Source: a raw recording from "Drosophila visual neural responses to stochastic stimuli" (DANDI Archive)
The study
The authors changed ion channel expression in single cell types of the fly's motion-detection circuit, to ask how the timing of excitatory and inhibitory inputs bears on the speed tuning of direction-selective T4 (light edges) and T5 (dark edges) cells. T4 receives excitation from Mi1 and Tm3 and inhibition from Mi4 and CT1.

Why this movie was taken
It is one of many recordings from manipulated and control flies, collected to compare T4/T5 responses; it was not picked for what it shows and may be uneventful. Living female Drosophila, optic lobe, two-photon imaging (930 nm); T4 and T5 express GCaMP6f (brighter when calcium rises); the potassium channel slowpoke is overexpressed in Mi1. Left: fluorescence, fixed contrast. Right: dF/F against each pixel's 25th percentile, black -100%, white +584%. Clip 0-59.69 s, 195 frames, each averaging 4 raw frames (about 0.31 s, assuming 13 Hz; the header's 3 Hz is taken as an error). It covers only raw frames 1-780 of 12762. The session included random gratings, but stimulus content and times in this clip are not stored. Already motion-corrected: jumps and black margins can remain (167 raw frames shifted over 8 px). Stripes or uniform flicker are probably stray stimulus light. Bleaching uncorrected; scale unknown; orientation may be rotated or mirrored.

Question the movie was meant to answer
Do the T4/T5 signals change during this minute, and if so where, when and how, as distinct from movement or stray light?

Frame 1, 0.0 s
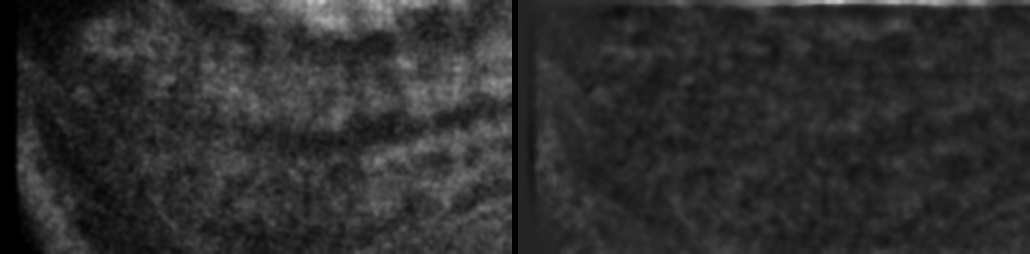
T4 and T5 are the first direction-selective neurons in the fly's motion pathway, and here they are near their resting calcium level. Each compares inputs from neighbouring points in visual space. T4 dendrites in the medulla combine excitation from Mi1 and Tm3 with inhibition from Mi4 and CT1, so a moving light edge depolarises the cell strongly only in its preferred direction. T5 does the equivalent for dark edges in the lobula, and both send axons to the four direction-sorted layers of the lobula plate.

Slowpoke is a calcium-activated potassium channel. Extra copies in Mi1 probably alter the time course of T4's excitation and thus its speed tuning. Only T4 and T5 carry GCaMP6f, so any effect of Mi1 must be read through them.

The labelled neurites form broad bands separated by dim seams, consistent with layered optic-lobe neuropil, though I cannot assign layers or separate T4 from T5. The band at the upper edge is brighter, which may reflect denser labelling as much as higher calcium. The dF/F is low and nearly even, with no column or layer standing out; the bright strip along its top margin is probably a motion-correction edge, not activity.

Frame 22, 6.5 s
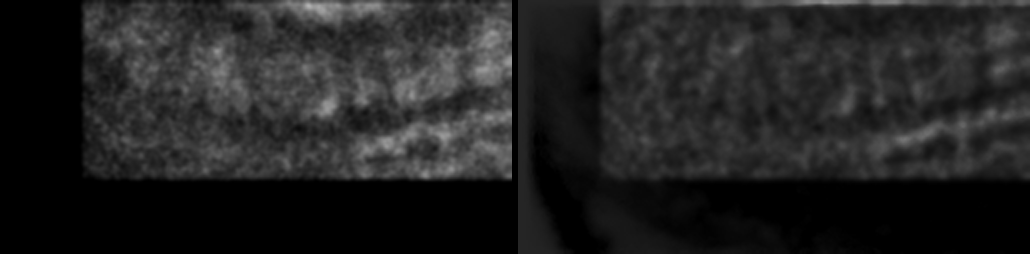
The optic lobe's image is displaced during these seconds, and T4 and T5 show no calcium change that can be separated from that displacement. The living fly may be moving: proboscis, leg or gut muscle contractions can push the brain under the objective. A jump left by earlier alignment would look much the same, and at 6.5 s the realigned layers keep the fine texture they had at 5.8 s, so the focal plane barely changed there. Wide empty margins at 3.1, 4.3 and 6.5 s show how far the tissue had to be realigned.

At 4.3 s the brightly labelled neuropil seems to flare, but it has also slid deeper into the field, and the dF/F bands follow the layers across the lobe. That is what misaligned anatomy produces; T4/T5 responding to motion could also fill a layer, but would not displace it. By 5.5 s the layers are back and dF/F is again low and even.

A small spot of neurite beside the dark seam is brighter at 3.1 and 6.5 s than in its fainter appearances between. It could be a local calcium rise in a few T4 or T5 processes, but both times coincide with large displacements, so I cannot yet count it as activity.

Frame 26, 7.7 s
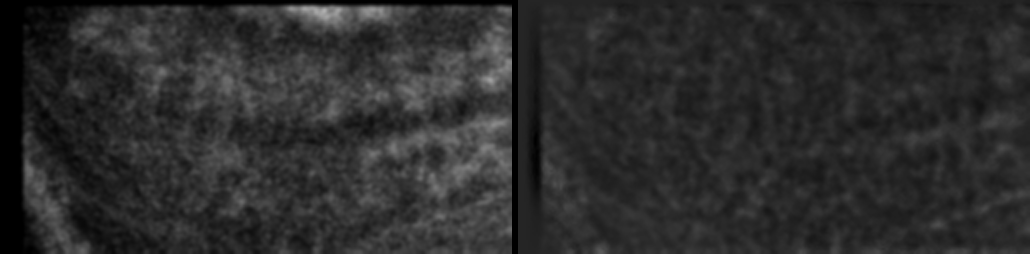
The fly's optic lobe settles back toward its earlier alignment, and T4 and T5 return to a low, even calcium signal with no layer or column left active. The seams stay aligned while the wide margins shrink, so the in-plane correction worked, although this alone cannot tell a moving brain from a jump in alignment. The return is not smooth: at 7.4 s the strip along the lower edge is only half as bright, because displaced and resettled raw frames were averaged together. That dimming is not inhibition.

The spot of neurite beside the seam is brightest at 6.8 s, at about twice its usual level, weaker at 7.1 s and lost in its surroundings by 7.7 s. It is still visible at 7.1 s after the lower margin has closed, and the texture around it stays in focus throughout, which slightly favours a local calcium rise; GCaMP6f in a few T4 or T5 processes could decay this fast. But the side margin is still wide then, and the band below the seam also loses dF/F as the lobe settles, so this reading stays tentative.

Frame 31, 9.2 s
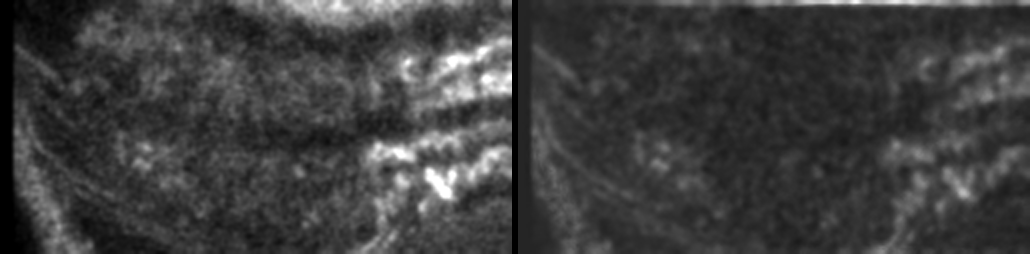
T4 and T5 now show the first change that looks like a real calcium rise, though a shift in focal depth may add to it. A small cluster near the lobe's side is faintly visible at 8.3 s. From 8.6 s short processes below the seam brighten, then strips on both sides of it, climbing steadily to more than twice their resting level at 9.2 s with matching dF/F. The seam stays put and the central neuropil remains dim, which argues against sideways movement or stray light across the field. The staggered start, with one oblique process joining only by 8.9 s, suits different T4/T5 groups being driven in turn. Calcium would enter as they depolarise, probably through visual motion: no stimulus time is stored, but in an unmanipulated control fly recorded in the same way T4 and T5 also burst from about 8.3 s.

The two strips on each side of the seam could be the four lobula plate layers, which is a guess. Fine processes at the opposite side also appear and the upper-edge band widens, so new tissue may have come into focus. The half-dim frame at 8.0 s is another realignment artefact, not inhibition.

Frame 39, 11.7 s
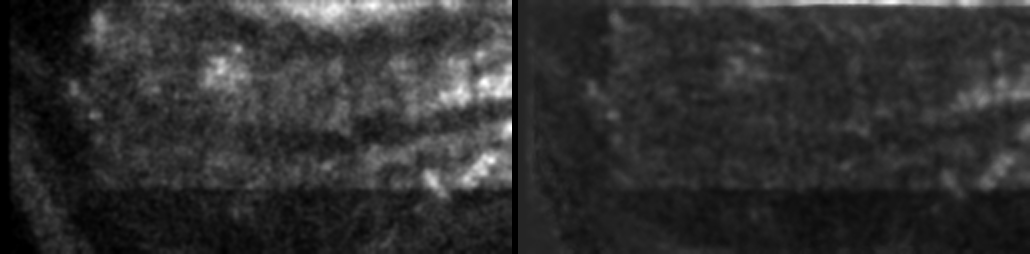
T4 and T5 lose much of the raised signal seen at 9.2 s, but different groups of neurites fade and light at different times, so calcium is probably falling in some while it rises in others. The strip just below the seam falls from about 2.5 times its resting brightness at 9.5 s to near rest by 11.7 s, while the oblique process beyond it stays near twice rest for most of that time. Because they fade unequally, uniform stray light is unlikely. In a control fly T4/T5 activity also runs down over these seconds, which suits a shared visual stimulus.

Fine paired processes below the seam emerge from 9.5 s, are clearest around 10.2-10.5 s and are gone by 11.4 s. A branched process above the seam is sharp at 10.5 and 10.8 s, then a diffuse patch at 11.4 and 11.7 s. Calcium decay would dim a neurite but not blur it. Averaging displaced with resettled raw frames can blur it, and the lobe may also have moved in depth, so focus still limits how far these late changes can be read. A wide side margin at 10.5-11.1 s marks the displacement.

The half-dim lower strip at 11.7 s is another realignment artefact.

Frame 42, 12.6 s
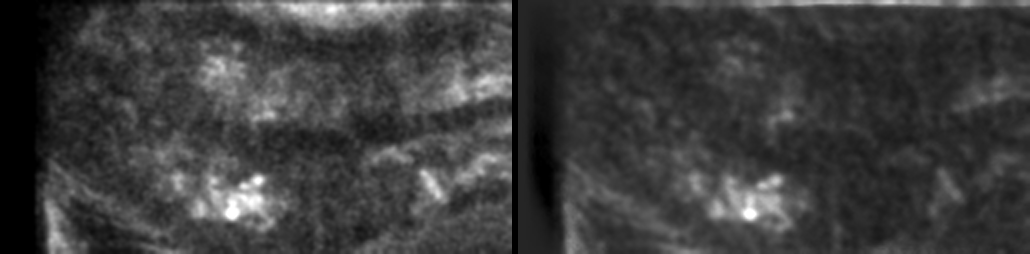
T4 and T5 now begin a travelling wave of calcium: groups of neurites light up one after another, starting near the lobe's side and advancing into the lobe. At 12.0 s, when the margins are widest, a few bright profiles lie at the edge of the remaining tissue. By 12.3 s bright patches lie further in, and by 12.6 s there is a cluster of bead-like profiles deep below the seam, with high dF/F, and a weaker patch above it.

The front has moved a sizeable part of the lobe's visible width in about 0.6 s while the seam and upper band stayed aligned, far more than any shift of the tissue left after realignment. T4/T5 terminals map visual space, so an edge or bar crossing the eye would activate neighbours in this order. No stimulus times are stored, but both unmanipulated control flies show a similar sweep at almost the same recording time, which points to a shared visual stimulus. The beads are probably swellings of T4/T5 axon terminals.

The margins are wide and fibres sharpen at the lobe's side, so a change of focus may add to the brightness there. The strips beside the seam do not brighten together with the cluster, which argues against stray light or a response across the whole lobe.

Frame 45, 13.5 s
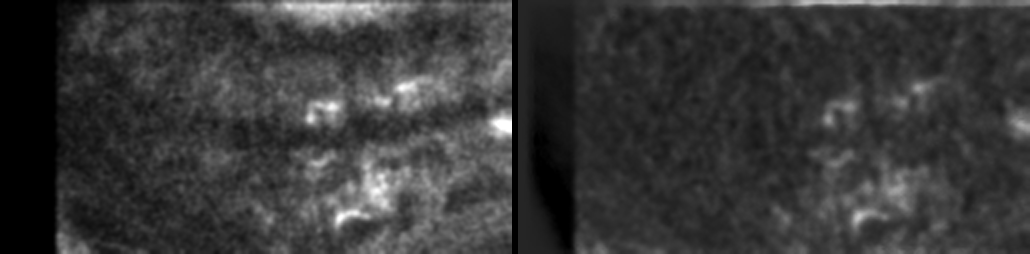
T4 and T5 pass calcium activity on from one group of neurites to the next, as the wave that entered near the lobe's side crosses to the opposite edge. Active patches lie on both sides of the seam and advance together, while the seam and upper band hold still. The cluster below the seam peaks at 12.6-12.9 s, fades by 13.2 s and is succeeded by patches further along. Above the seam, a bright cluster at 12.9 s gives way to a small ring-like arbor at 13.2 s, which stays in place at 13.5 s as another patch lights up ahead.

Because T4/T5 arbors map visual space, a moving edge would activate neighbours in this order; stimulus times are not stored, but control flies show a sweep in the same direction at almost the same recording time. Below the seam the wave keeps mainly to a deep strip. The lobula plate sorts T4/T5 terminals into layers by preferred direction (PMC7069908), so one layer may dominate, which is a guess.

Focal depth probably contributes little to the sweep itself, since the surrounding texture holds from 13.2 s on. Fibres at the lobe's lower side and the oblique process do fade, and the margin remains wide.

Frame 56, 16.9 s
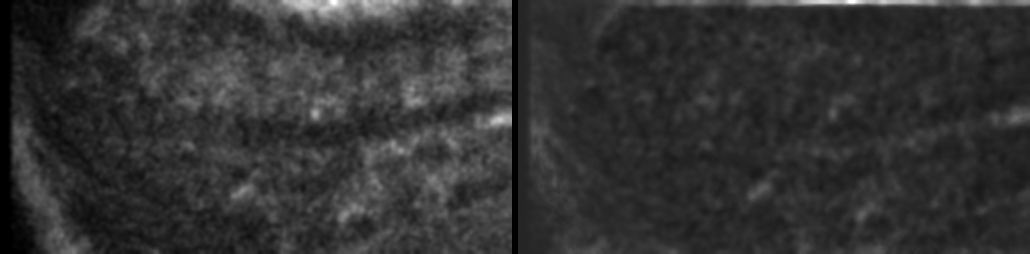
T4 and T5 finish the sweep at the lobe's opposite edge, and then a few of the same neurites light up again in place. The larger arbor above the seam is brightest at 13.8 s, when the small ring-like arbor has already faded; at 14.2 s a process below the seam and the spot at the far edge are bright. All have dimmed by 14.8 s, a decay GCaMP6f can follow.

The small arbor and the curved process below it then return by 15.4 s, with the margin still as wide as at 13.5 s. The small arbor stays in register as the lobe settles at 15.7 s, and the larger one brightens again, at one corner, at 16.3 s. Neurites that fade and relight in the same outline are hard to explain by movement, so this supports calcium. The relighting is weaker and confined to a few sites, so it is not a second sweep of the lobe; it may be a response to different motion, or spontaneous activity.

By 16.9 s most of this activity has subsided. The fibre band reappearing along the lobe's side is returning tissue, not a response.

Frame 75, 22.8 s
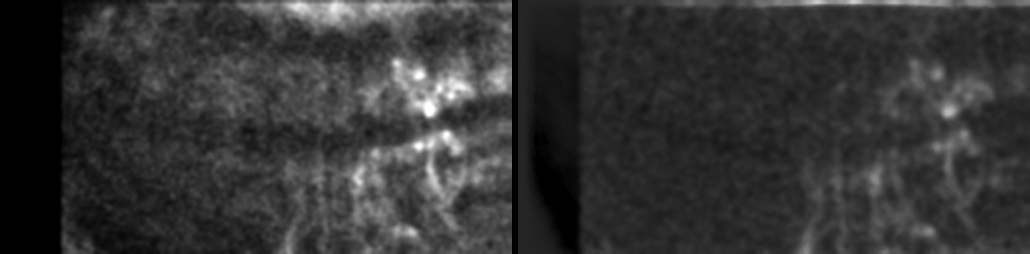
T4 and T5 flicker locally while the lobe is nearly still, then a much larger group activates at the far side of the lobe. Around 17.8 s a spot near the lobe's side, a process below the seam and neurites at the far edge are bright. A different segment just below the seam brightens from 18.5 s, is strongest at 19.7 s at about twice its resting level, and is near rest by 20.3 s, when neighbouring neurites toward the far edge take over briefly. Small spots near the lobe's side are also active at 19.1-19.7 s. The margin, side fibres and upper band hardly shift, so neither movement nor stray light explains this well. Small groups are probably depolarising separately, whether visually driven or spontaneous.

A curved process is faint at 21.8 s. By 22.2 s it is clear, with bead-like swellings beside it and fine parallel processes below, and at 22.8 s the whole cluster is bright on both sides of the seam. These resemble T4/T5 axons and their terminals in neighbouring layers, which is a guess. The rise begins before the margin opens at 22.5 s and the neurites keep their outline across that displacement, so rising calcium explains it better than a new focal depth.

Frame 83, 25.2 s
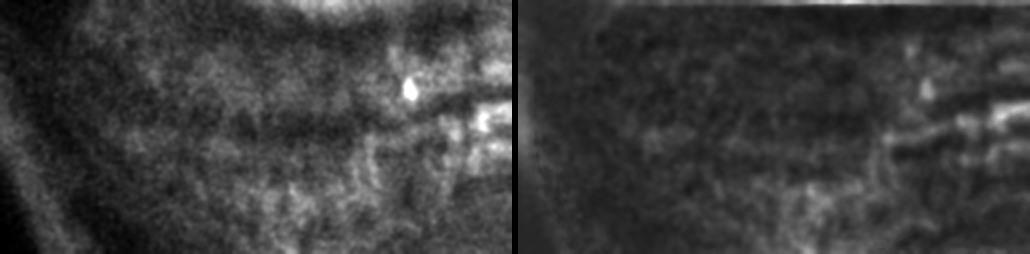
T4 and T5 carry a second wave of calcium from the lobe's side toward its opposite edge, while calcium falls in the earlier cluster. The bead-like swellings on both sides of the seam and the curved process keep their shape at 23.1 s although the lobe has slid back and its side fibres have returned, and they have faded by 24.3 s.

As they fade, two small spots light up near the lobe's side, peaking at 24.0 s. A cluster deeper into the lobe follows at 24.3 s, another further along at 24.9 s, and patches further still at 25.2 s, all below the seam and mainly in the deep strip used by the wave at 12-14 s. A hooked process at the far edge peaks at 24.3 s. The front moves steadily and much farther than the tissue does, so a moving edge or bar crossing neighbouring receptive fields is a better explanation than tilt. Other flies, one of them an unmanipulated control with an especially clear wave, show a sweep in the same direction at this recording time.

At 24.9 s detail blurs, and at 25.2 s paired bright and dark dF/F lines follow the layers, a sign of residual misalignment. The raised strip along the seam is therefore doubtful, though the compact spot above it may be active.

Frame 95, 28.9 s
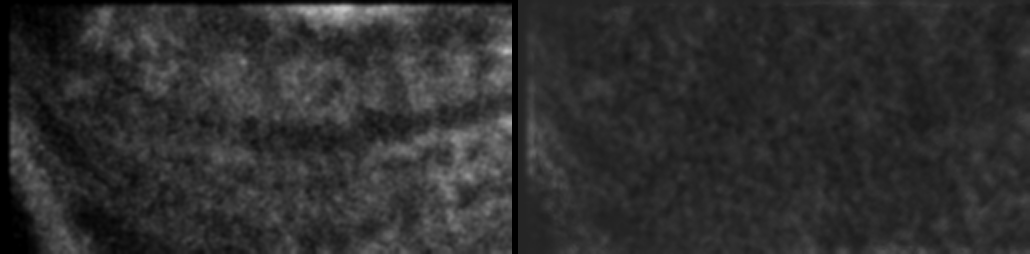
T4 and T5 complete the second sweep and return to a low, even calcium level. A bright chain of neurites below the seam at 25.5 and 25.8 s is the last patch of the wave, and most of it has faded by 26.5 s. The lobe is displaced over this first second, with a wide upper margin at 26.2 s, so calcium decay and neurites leaving focus cannot be fully told apart. The compact spot above the seam is gone by 25.8 s; a loss this abrupt makes it less secure as activity.

A short process just below the seam stays bright from 26.2 to 27.1 s and is near its surroundings by 28.0 s. From 26.8 s the seam and side fibres barely move, so its fade is probably calcium being cleared, at a pace GCaMP6f can report. Because it was already raised while the lobe was settling, it is better read as the tail of the earlier activity than as a separate response.

By 28.9 s the layers remain visible but dF/F is nearly flat, so what is left is mostly resting fluorescence. Without stimulus times, this quiet could mean no motion on screen or motion outside these cells' receptive fields.

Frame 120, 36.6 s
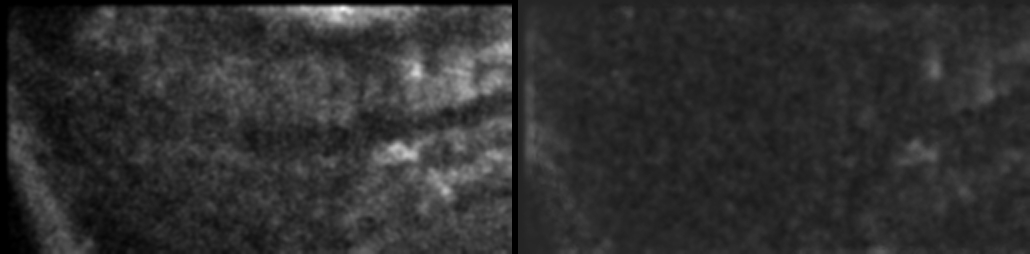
T4 and T5 pass from quiet through a displacement of the lobe into a new travelling wave of calcium, this time running the opposite way, from the far edge toward the lobe's side. At 31.4 s the layers blur out and margins open; the raised dF/F along the seam then is displaced or defocused tissue filling a normally dim gap, not a response. By 32.6 s the layers are back and nearly quiet.

The wave starts at 33.5-33.8 s in an arbor above the seam and bead-like swellings below it, near the far edge. At 34.2 and 34.5 s the swellings lit lie midway across, at 34.8-35.1 s nearer the side, and at 35.4-35.7 s a beaded chain beside the side fibres is bright; it is gone by 36.6 s. Each group fades as the next lights. The crossing takes about 2 s and covers far more distance than the tissue shifts. Other flies, including both unmanipulated controls, sweep in the same direction at almost the same recording time, so an edge or bar crossing the eye is the likeliest cause. Below the seam this wave keeps to a strip close to the seam, not the deeper strip used by the earlier waves, as expected if opposite directions drive different lobula plate layers.

Behind the front, the patch below the seam and a forked process farther from it light from 35.1-35.4 s and are dimmer by 36.6 s.

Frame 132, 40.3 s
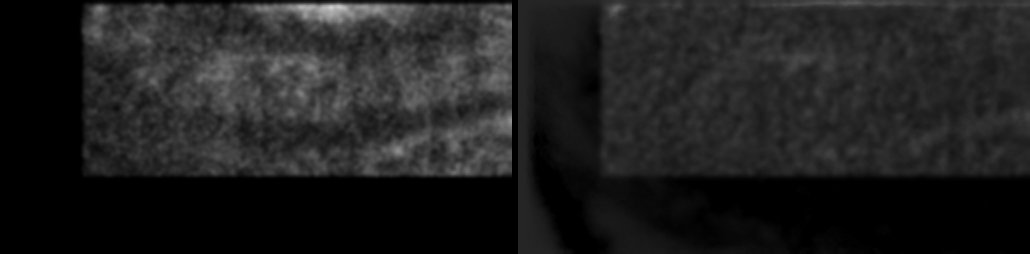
T4 and T5 fire a second local burst in neurites already active, then let calcium fall to a quiet level before the lobe is displaced again. From 36.9 s the patch below the seam and the forked process flare with matching dF/F, as do a small spot beyond them and, more weakly, neurites above the seam. Both the patch and the fork had dipped at 36.6 s, so this is a second rise at the same sites.

The seam and side fibres hold still through 39.7 s, and the neurites dim in place without blurring, so this is strong evidence for calcium. The patch and fork fade together, perhaps because they share a cell or input, while a strip farther along brightens at 38.5 s. The decline takes about 2 s, slower than GCaMP6f usually decays after a brief event, so weakening input probably continued.

At 40.3 s wide margins mark another displacement. Black dF/F there means missing tissue, not inhibition, and the remaining neuropil shows no clear response.

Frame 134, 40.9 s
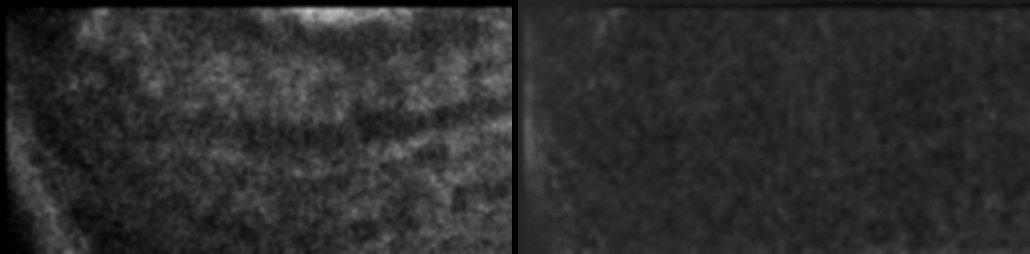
T4 and T5 stay at a low, even calcium level while the optic lobe's image returns to its earlier alignment within about 0.6 s. The lower neuropil and side fibres return at roughly half brightness at 40.6 s and fully by 40.9 s. That step comes from averaging displaced and resettled raw frames, so it is not calcium recovering from inhibition. The slightly raised dF/F along the lobe's extreme side is probably an edge effect too.

The region that held the forked process shows only faint texture and almost flat dF/F, so the burst at 37.2 s has cleared and the missing tissue was not hiding a lasting response.

The tissue still visible at 40.3 s keeps the same fine texture as before and after, so the focal plane did not change. Nearly the same displacement also occurred at 6.5-6.8 s. The fly may repeat a stereotyped movement, or an alignment step may have jumped without the brain moving at all, so this case cannot show whether movement activates T4 and T5.

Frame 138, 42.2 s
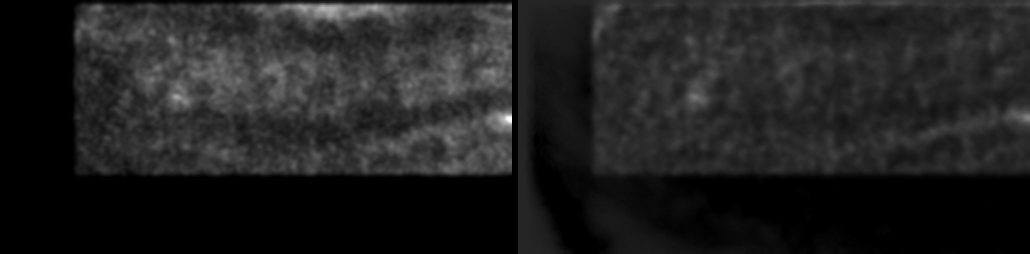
A few T4 or T5 neurites probably begin a new calcium rise just before the lobe is displaced again, while most of the labelled neuropil stays quiet. A compact spot beside the seam at the far edge is faintly raised at 41.2 s and clearly bright by 41.5 s, with the side fibres and layers still in place. It stays bright at 41.8 and 42.2 s after the displacement. Because its onset precedes the shift, local depolarisation explains it better than movement, although the field cuts it off and tissue just outside could have edged in.

A second patch, above the seam near the lobe's side, is faint in dF/F at 41.5 s and strengthens to about twice its resting brightness at 42.2 s. Most of its rise overlaps the displacement, but the surrounding texture stays in focus, so calcium is the likelier cause. The thin raised dF/F line along the layer below the seam at 42.2 s is probably slight misalignment.

The half-dim lower neuropil at 41.8 s and its loss at 42.2 s reflect displacement, not inhibition.

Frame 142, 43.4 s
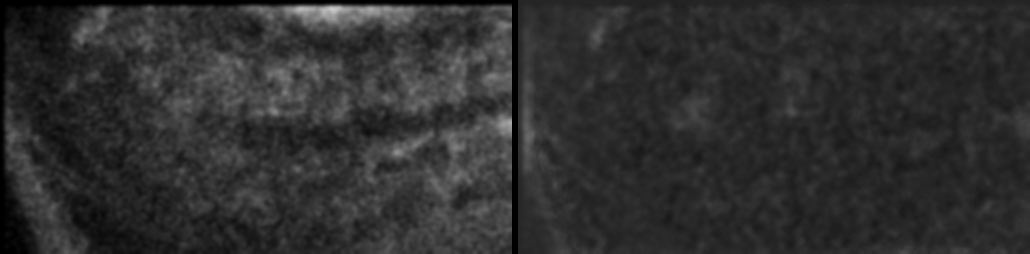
A small group of T4 or T5 neurites above the seam stays active for about a second and then loses calcium, while most of the labelled neuropil remains near rest. The patch near the lobe's side keeps roughly its place from 42.2 s, is clearest in dF/F at 42.8 s and is only a faint, diffuse glow by 43.4 s. It persists while the lobe partly returns, shifts again and comes back, so I now give focal depth less weight in its rise. Its fade coincides with resettling and may still include defocus.

A smaller spot farther along the same layer appears at 43.1 s and weakens by 43.4 s. It could be a neighbouring group activated next, but one brief, weak spot during movement is poor evidence for a moving edge. The far-edge spot dips at 42.5 s, recovers and dims by 43.4 s; being cut off by the field, it could partly reflect displacement.

The oblique process below the seam is sharper at 43.4 s with almost no dF/F, so it is probably resting anatomy in better focus.

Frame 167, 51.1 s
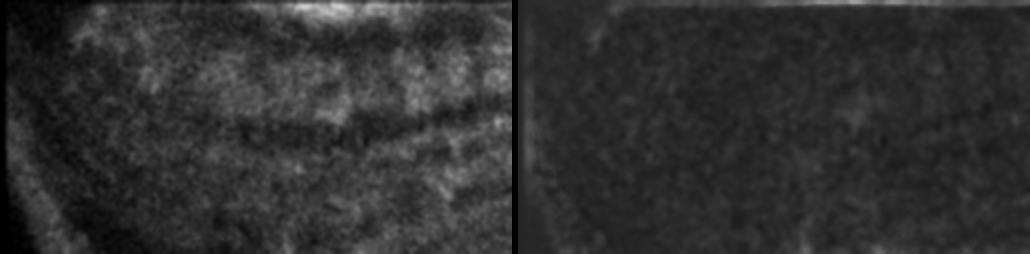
T4 and T5 carry another wave of calcium across the lobe, from the far edge toward the lobe's side, while the seam and side fibres stay nearly in place. At 44.6 s dF/F is flat. At 45.8 s a compact cluster above the seam near the far edge is very bright. The bright front then moves step by step: further in on both sides of the seam at 46.2 and 46.5 s, into a dense group of terminals below the seam with fine axon-like processes leading to it at 46.8 and 47.1 s, then to bead-like swellings near the lobe's side at 47.4-47.7 s. By 48.3 s most of it is gone.

The crossing takes about 2 s, each site is active for roughly a second, and the tissue shifts only slightly, so neither movement nor stray light can explain it. An edge or bar crossing the retinotopic map would do so. Both unmanipulated control flies sweep in this direction at the same recording time, which points to a shared visual stimulus. Below the seam the front keeps to the strip nearest it, as in the wave at 33.5-35.7 s.

From 48.9 s a row of neurites just above the seam brightens in place, with fine processes crossing the layers below, and is clearest at 49.5 s; it fades by 50.8 s, leaving a faint remnant at 51.1 s. The raised strip at the upper edge, where the bright band widens, probably reflects a small realignment.

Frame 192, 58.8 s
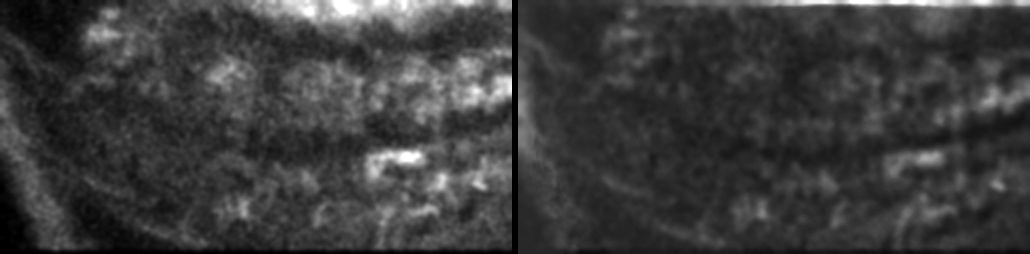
T4 and T5 stay near resting calcium for about five seconds, then activate at one site and, by 58.8 s, at many. Through 56.3 s the layers remain visible with little local dF/F. At 57.5 s a compact cluster just above the seam at the far edge is bright while most other neurites are quiet. The seam and side fibres barely shift, so local depolarisation is the likeliest cause.

By 58.8 s that cluster is less intense but its strip is raised over a longer stretch, a short process just below the seam is very bright, and scattered neurites have brightened deeper below it and near the lobe's side. The seam stays dark, which argues against uniform stray light. Unlike the travelling waves, these sites do not light in order across the lobe; they rise together along strips on both sides of the seam, much as in the burst at 8.6-10 s. Motion in a direction that does not run along this plane could recruit T4/T5 cells in this way, which is a guess. A control fly bursts at almost the same recording time, which supports a visual cause. Thin curved fibres also sharpen near the side, so a change in focal depth may add to the rise.

The upper band, already wide by about 48 s, stays wide, so its raised edge reflects lasting displacement.

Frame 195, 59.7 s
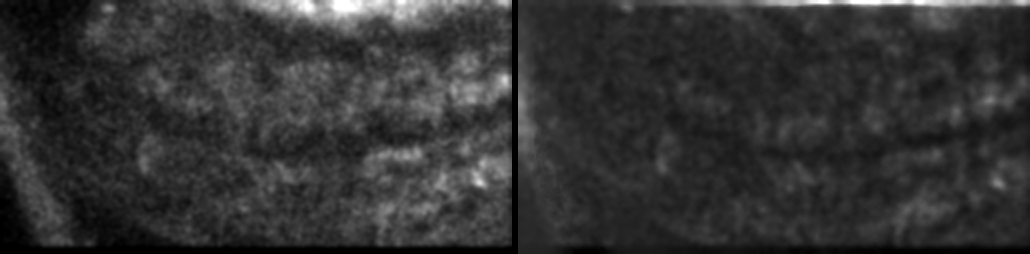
T4 and T5 lose calcium at most of the sites that were active at 58.8 s, while a few others rise weakly. The short hooked process just below the seam dims at each step but keeps its outline and place until 59.4 s, and only a faint bar remains at 59.7 s. A defocused neurite would blur, so this is probably calcium being cleared after input weakened, at a pace GCaMP6f can report. The cluster above the seam and the patches near the lobe's side also fade, but a spot deeper at the far edge persists, so the decline is not uniform stray light.

A small curved process near the lobe's side emerges at 59.4 s and is clearer at 59.7 s, perhaps another group being recruited. The thin side fibres fade meanwhile, so focal depth may still contribute.

Over this minute T4/T5 signals do change, both in brief local bursts and in four waves that cross the lobe, two in each direction. Matching waves in other flies at almost the same recording times make a visual cause very likely. Whether extra slowpoke in Mi1 shaped their timing cannot be judged without stimulus times and a matched comparison with controls.

